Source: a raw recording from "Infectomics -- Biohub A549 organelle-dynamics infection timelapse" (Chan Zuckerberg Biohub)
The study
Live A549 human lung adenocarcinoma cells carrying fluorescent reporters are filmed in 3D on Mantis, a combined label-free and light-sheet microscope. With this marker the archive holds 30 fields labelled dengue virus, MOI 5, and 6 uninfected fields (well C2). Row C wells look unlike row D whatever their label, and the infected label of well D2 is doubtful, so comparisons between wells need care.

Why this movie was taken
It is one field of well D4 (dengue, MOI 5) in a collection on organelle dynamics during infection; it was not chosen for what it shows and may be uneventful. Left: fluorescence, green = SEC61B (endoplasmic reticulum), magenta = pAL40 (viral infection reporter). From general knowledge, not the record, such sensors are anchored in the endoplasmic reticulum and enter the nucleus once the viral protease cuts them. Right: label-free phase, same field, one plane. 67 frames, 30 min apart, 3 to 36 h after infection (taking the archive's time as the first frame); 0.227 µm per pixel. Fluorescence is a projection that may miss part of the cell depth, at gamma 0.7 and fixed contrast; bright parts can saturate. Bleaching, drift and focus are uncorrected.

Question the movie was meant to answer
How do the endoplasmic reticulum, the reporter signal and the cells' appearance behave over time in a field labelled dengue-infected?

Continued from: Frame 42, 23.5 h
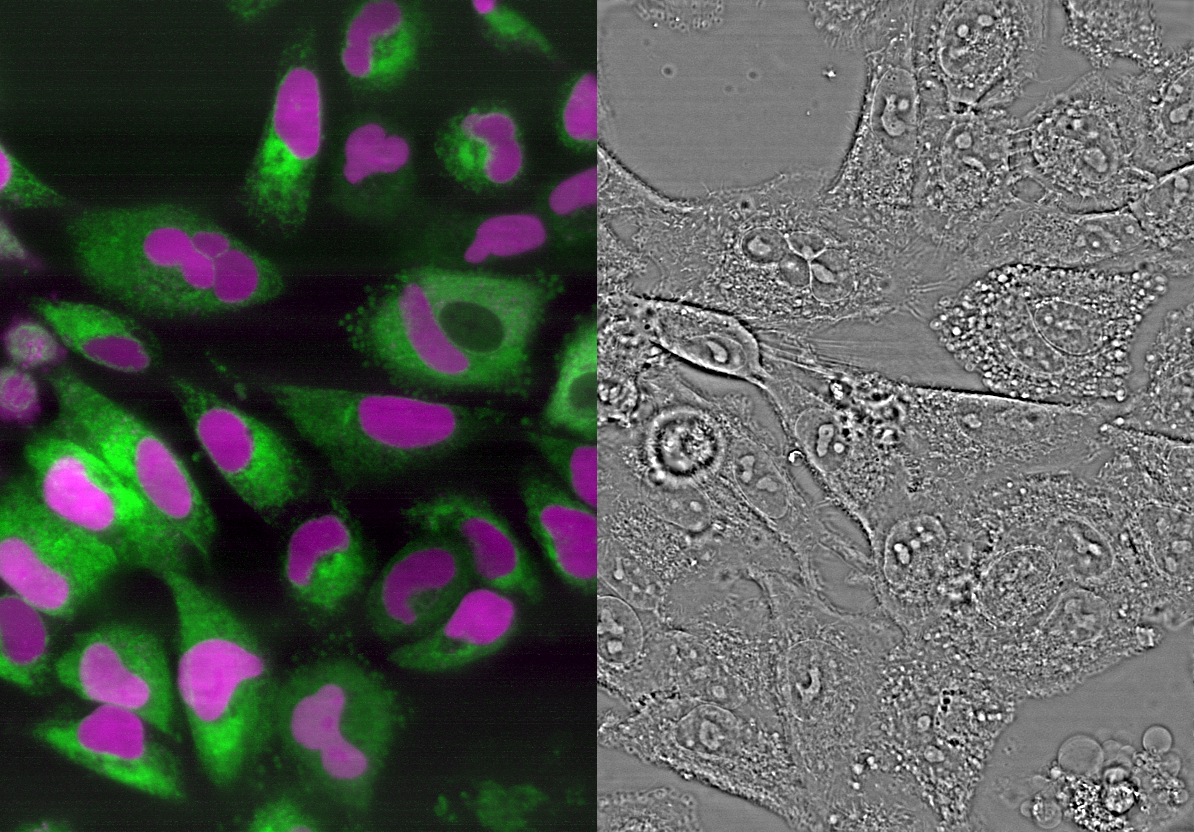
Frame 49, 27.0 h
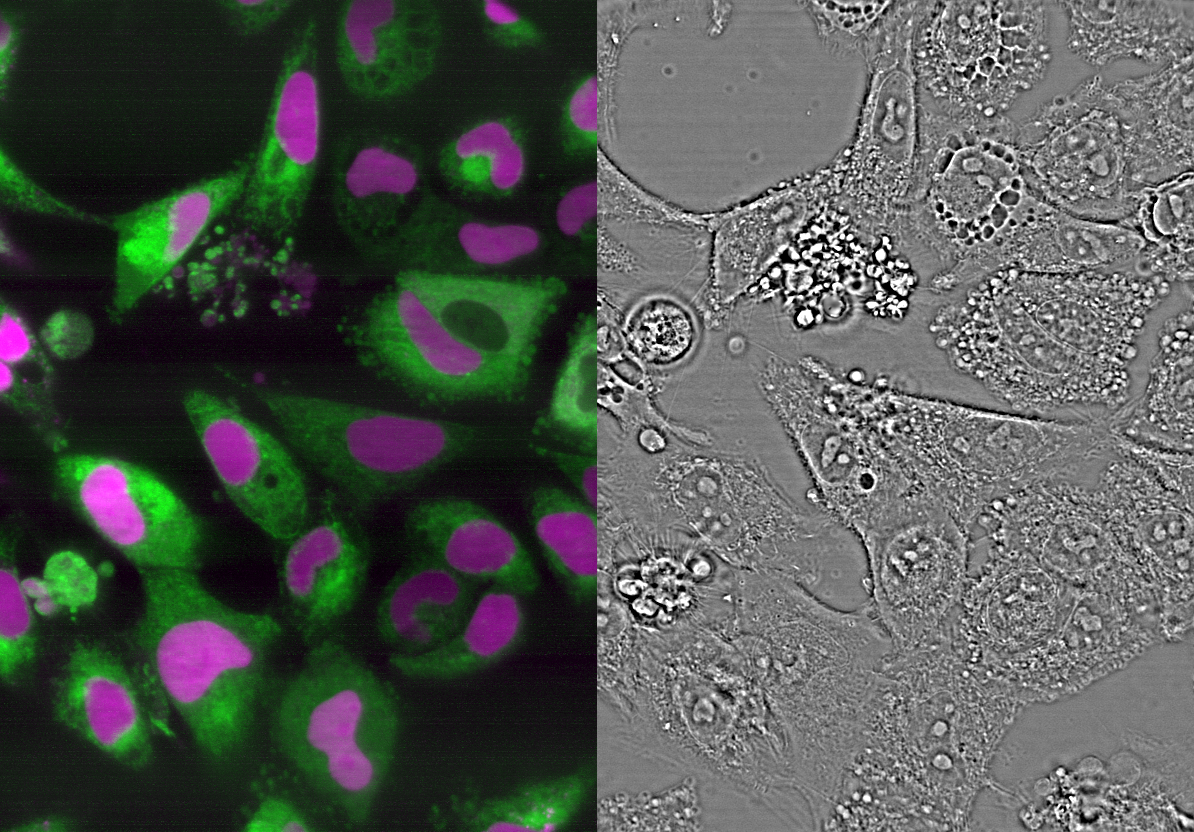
Death now accelerates among reporter-positive cells. The multi-compartment cell looks intact at 24.5 h, but by 25 h has broken into blebs around a small reporter-containing remnant, which scatters into vesicles by 27 h. The upper of two adjoining cells at lower left collapses by 25 h, and a cell near the left edge shrinks to a rounded ER mass between 26.5 and 27 h. Fast blebbing and fragmentation fit apoptosis, and three such deaths strengthen the case for virus-induced killing, though nearly all cells are now reporter-positive.

A slower change starts in two upper cells: large vacuoles surround the nucleus from about 25–26 h; in the topmost, SEC61B-marked ER is left as a mesh between them. Zika virus is known to cause ER-derived vacuolation (PMC6971992), but swollen endosomes could also displace ER.

The left-edge bodies have bright, compact nuclei from 24 h, so that event was division. The elongated neighbour crawls into the dead cell's space by 26 h, and the older round corpse shifts with it. That corpse shows both markers again at 25 h, so it had only left the imaged depth and still holds protein 5 h after dying. The granular cell is unchanged.

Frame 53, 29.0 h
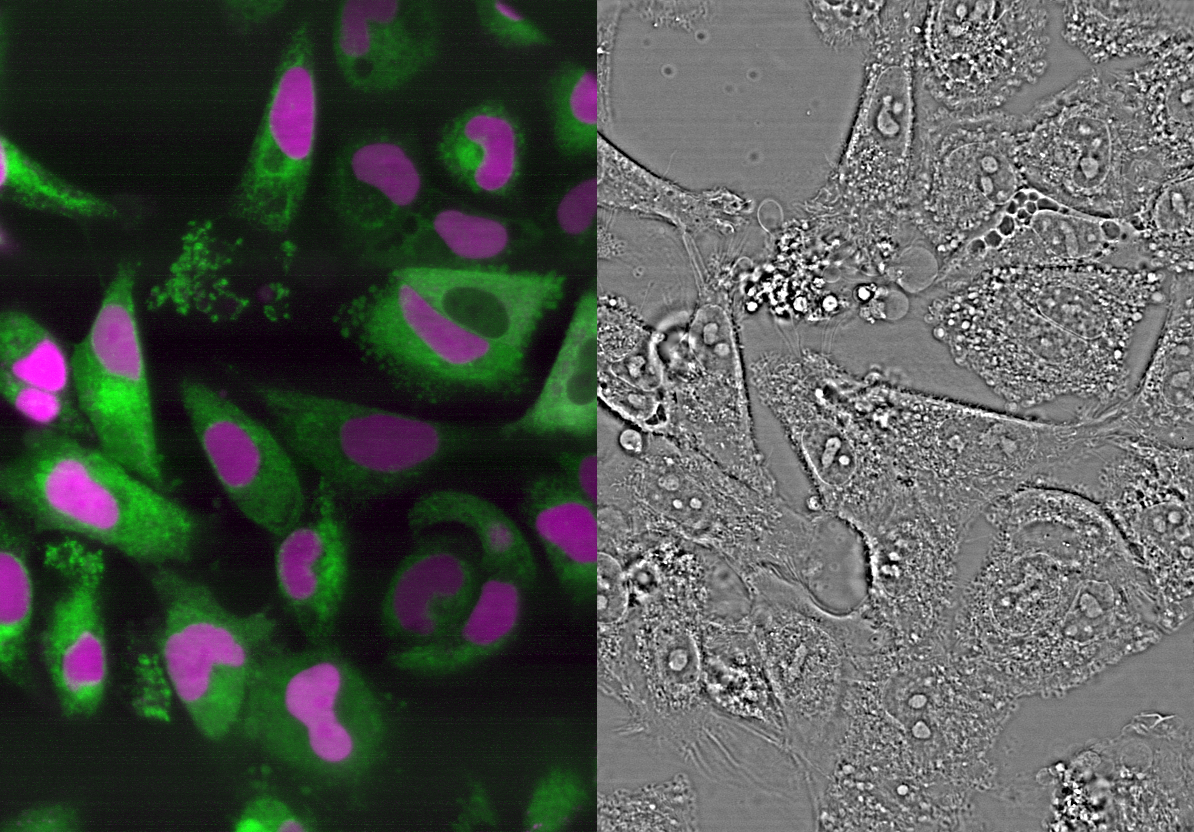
Vacuolation proves largely reversible. The two upper cells lose most of their large vacuoles by 28.5–29 h, while their nuclei stay reporter-filled. In the topmost cell the SEC61B mesh also partly closes, leaving a few larger holes, so focus alone is unlikely. A cluster persists between the other cell and its lower neighbour. Fusion, exocytosis or fluid loss could empty them; they were not a direct step to death here.

In the multi-compartment corpse, clear reporter-containing blebs swell by 28.5 h, then lose their signal by 29 h, while SEC61B-marked fragments remain. This fits membrane rupture releasing soluble reporter but leaving membrane-anchored SEC61B.

In the right-hand trio, the upper cell's nucleus flattens by 28.5 h, then shrinks to a faint remnant by 29 h as its body becomes a thin arc around its partners. Without reporter flooding the cell, early death or nuclear rupture seems likelier than mitosis, but this is unresolved.

The elongated cell releases its neighbour and crawls down beside the bright daughters, so reporter-positive cells remain motile. A cell reaching in from the right edge keeps an ER-rich cytoplasm and a reporter-poor nucleus, so not every cell has switched even now.

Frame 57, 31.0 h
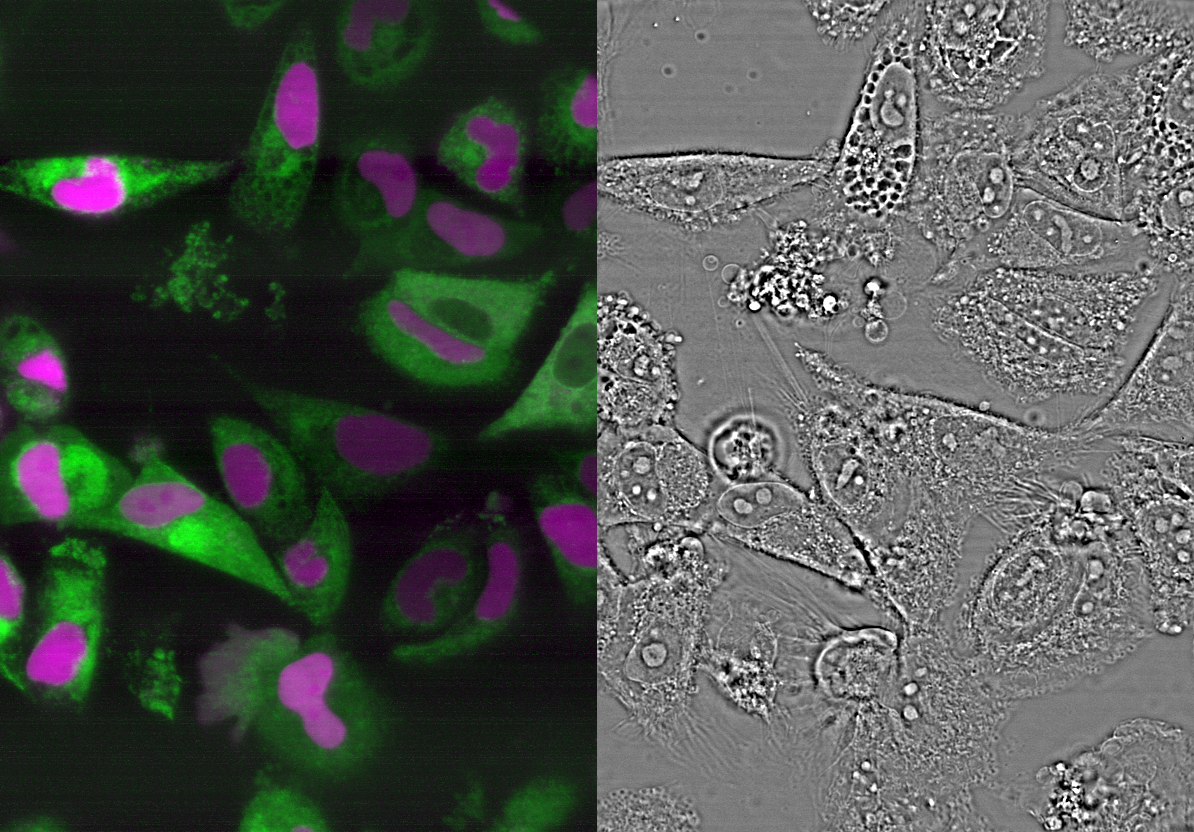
Nuclear compartments fail or empty in some cells. In the kidney-nucleus cell near the lower free edge, the body narrows by 29.5 h, the nuclear reporter shrinks to a patchy C by 30 h, and from 30.5 h weak reporter fills a ragged cell with no nucleus, anchored by retraction fibres. Nuclear rupture and early death seem likelier than mitosis, since no chromosome area or daughters appear, though this is unsettled. At the left edge, the lower of the two bright daughter nuclei fades away by 30.5 h, perhaps through rupture or by leaving the imaged depth.

The trio's upper cell becomes a blebbed cluster by 29.5 h, settling it as death; its partners persist.

Vacuolation recurs: the older cluster disappears, while the spindle-shaped upper cell fills with vacuoles from 30 h, its ER becoming a mesh around an intact nucleus. One left-hand cell gathers ER into a dense mass against its flattening nucleus, and a bright cell crawls in above, so reporter-positive cells still remodel and move.

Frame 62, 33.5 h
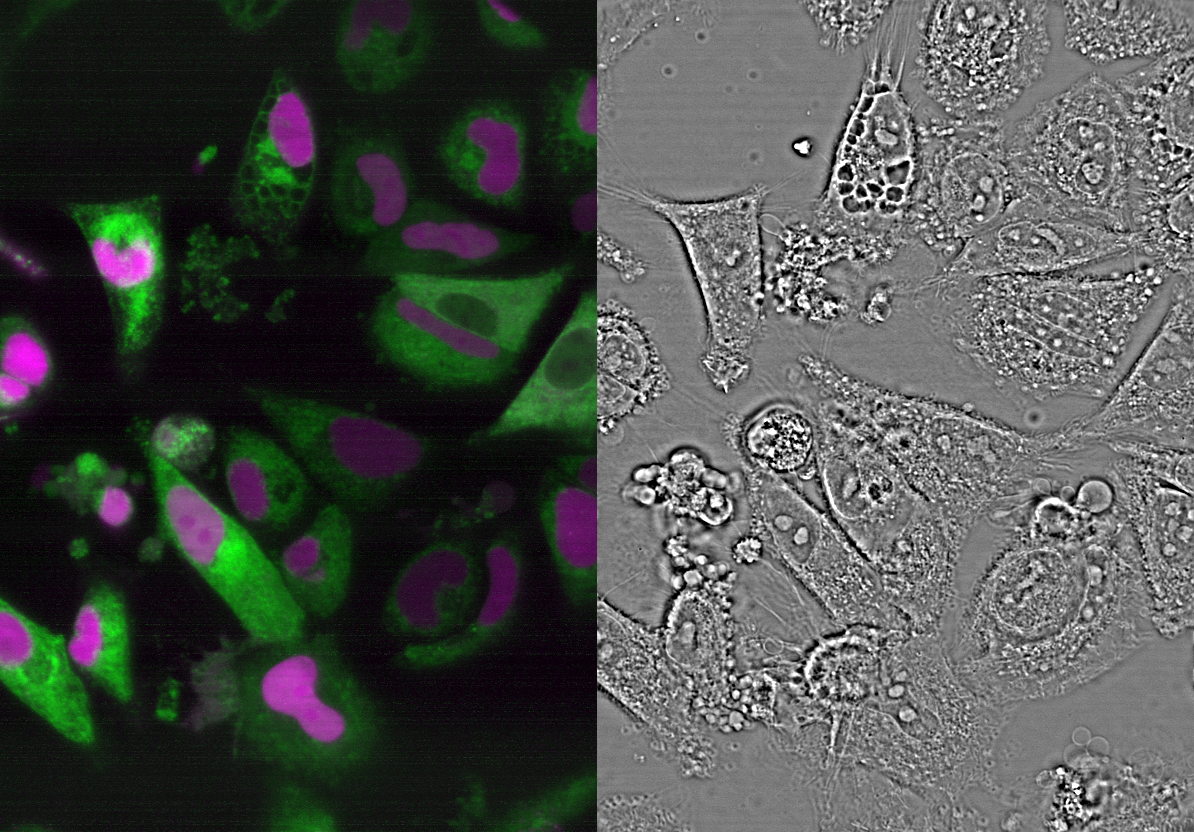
Another strongly reporter-positive cell dies abruptly. The left-hand cell with ER packed against its flattened nucleus holds that arrangement through 33 h, but by 33.5 h it is a cluster of blebs around a small, bright nuclear remnant, which fits apoptosis. Its elongated neighbour survives, narrows and keeps its nucleus. The ragged, nucleus-free cell near the lower free edge fades without producing daughters, which strengthens the case for death over mitosis.

At the left edge, a second reporter-filled nucleus reappears from 32 h, so the loss I noted there was probably movement out of view or a repaired rupture, not death. In the upper right, one cell's nuclear signal falls to about half at 31.5 h as its cytoplasmic reporter doubles, then refills by 32 h; transient rupture with re-import is possible, though this rests on one time point.

The granular "cell" now separates into two. By 33 h a sharp edge divides a brighter ER region around the round, reporter-poor nucleus from a dimmer one beside the reporter-filled crescent, now a rod. They are probably touching cells in opposite reporter states.

In the vacuolated cell, vacuoles become fewer and larger, probably by fusion, while the nucleus stays intact. The bright crawling cell turns downward, so it remains motile.

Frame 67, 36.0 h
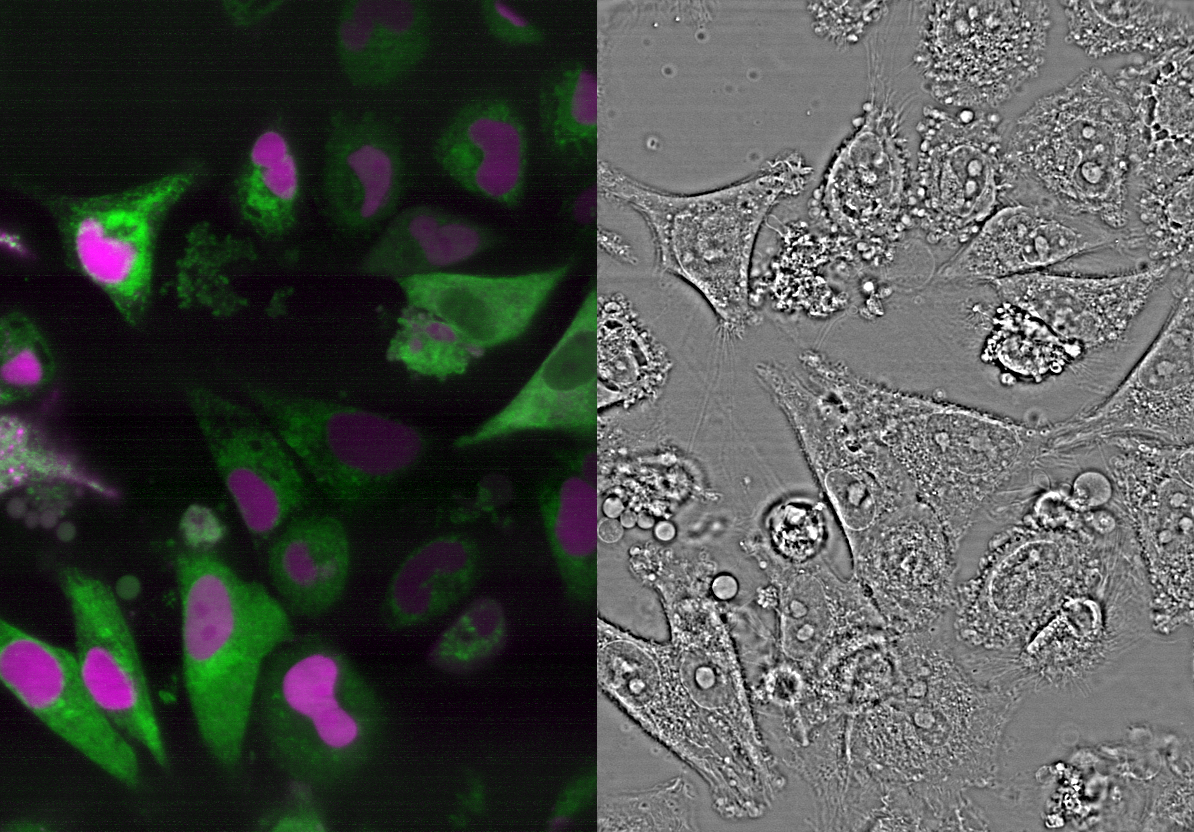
Death continues among reporter-positive cells, while one nucleus shows that loss of its contents can be reversed. In the cell near the lower free edge, the bilobed nucleus drops to a little over half its signal at 35–35.5 h while cytoplasmic reporter more than doubles, then refills by 36 h without dividing. Lasting two time points, this strengthens the case for transient envelope rupture, repair and re-import.

The cell with the rod-shaped nucleus retracts onto fibres at 35.5 h and is a blebbed mass by 36 h, which fits apoptosis. Its touching neighbour survives with its round nucleus still reporter-poor, confirming that the granular "cell" was two cells with different fates. The right-edge cell with a reporter-poor nucleus also survives. The trio's curved-nucleus cell shrinks from 35.5 h as its nucleus fades, so it is probably dying.

The vacuolated cell loses most vacuoles by 35.5–36 h but keeps a constricted nucleus, so vacuolation is again survivable. The bright crawler extends a long process, then retracts it by 35.5 h.

By the end, reporter release is widespread and death mostly follows it. An uninfected field and a probably uninfected one show neither the shift nor a thinning sheet by 36 h, so infection is the likeliest cause, though nothing here labels the virus.

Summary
The ER carries SEC61B, while the reporter appears to move from this membrane to the nucleus once released. At 3 h the reporter overlapped the ER and formed puncta, and nuclei held only dim signal. A wave of division at 4–8 h dispersed and restored that small nuclear pool. From 8–10 h cells began accumulating reporter in their nuclei at different times, the first clear pair being sisters born at 5 h. By 15.5 h most had bright nuclei and cytoplasm showing mainly SEC61B, and the reporter puncta had largely gone. Reporter-positive cells still crawled, and some divided at about 17, 19 and 23.5 h, so release did not immediately disable them. ER often gathered beside indented nuclei, and upper cells became vacuolated and largely recovered after 25 h. Two recent daughters died at about 11 h without strong nuclear reporter; at about 20 h a reporter-positive cell and a cell with almost no reporter died. From 25 h nearly all deaths were in reporter-positive cells, mostly by shrinkage and blebbing, leaving a sparser, corpse-strewn sheet by 36 h.

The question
The movie answers this well for behaviour: reporter moves from ER to nucleus cell by cell (8 versus 15.5 h), the ER persists but often becomes juxtanuclear (15.5 and 23.5 h), and cells later retract, bleb and die (25–36 h). Neighbours in opposite reporter states at 15.5 h argue against focus or bleaching and fit protease cleavage. The correlation between reporter and SEC61B fell from 0.80 at 3 h to about −0.1 at 15.5 h; a field of dengue well D3 did the same (0.42 to −0.16), while uninfected well C2 and doubtful, probably uninfected D2 stayed at 0.5–0.6. Cell-covered area fell by about a third here and a quarter in D3 but grew in D2. The onset near 8 h matches a similar ER-anchored sensor in dengue-infected cells (PMC9640912). Dengue is therefore the likeliest cause, but there is no direct viral marker, D2's label is uncertain and row C differs from row D. Indented nuclei were already present at 3 h, and once nearly every cell is positive, the reporter hardly predicts which will die.

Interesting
1. Some nuclei lost about half their reporter to the cytoplasm and refilled without dividing (31.5–32 h; 35–36 h). Transient envelope rupture and repair is likely, with moderate confidence; altered nuclear pores are an alternative, since dengue protease is reported to cleave nucleoporins (PMC7354628). A separate nuclear-import reporter, with BAF or ESCRT-III imaging, could test it.

2. The granular "cell" was two. One nucleus stayed reporter-poor from 13.5 to 36 h beside a crescent that filled from about 17 h; by 33 h a sharp edge separated their ER, and by 36 h the positive one had died while the other lived. That they are two cells is fairly certain by the end; whether they were sisters of the cell that rounded at 3.5 h, or one cell lying on another, is not. Staining for viral RNA or NS3 could show whether the survivor, and a similar cell at the right edge, escaped infection.

3. Vacuoles displaced the ER, into a mesh where it was bright enough to see, then largely emptied while the cells survived (25–29 and 30–36 h). Another large vacuolated cell appeared in D3 by 36 h, with none like it in the D2 frames compared, so a link to infection is possible. I am fairly sure of the reversal but unsure of the origin; endosome and ER-lumen markers could test it.

4. The corpse left at 20 h kept both markers to 36 h and often shifted with a crawling neighbour, so a dead cell's lost fluorescence can be a change of depth. Whether it was attached is a guess; 3D stacks would tell.

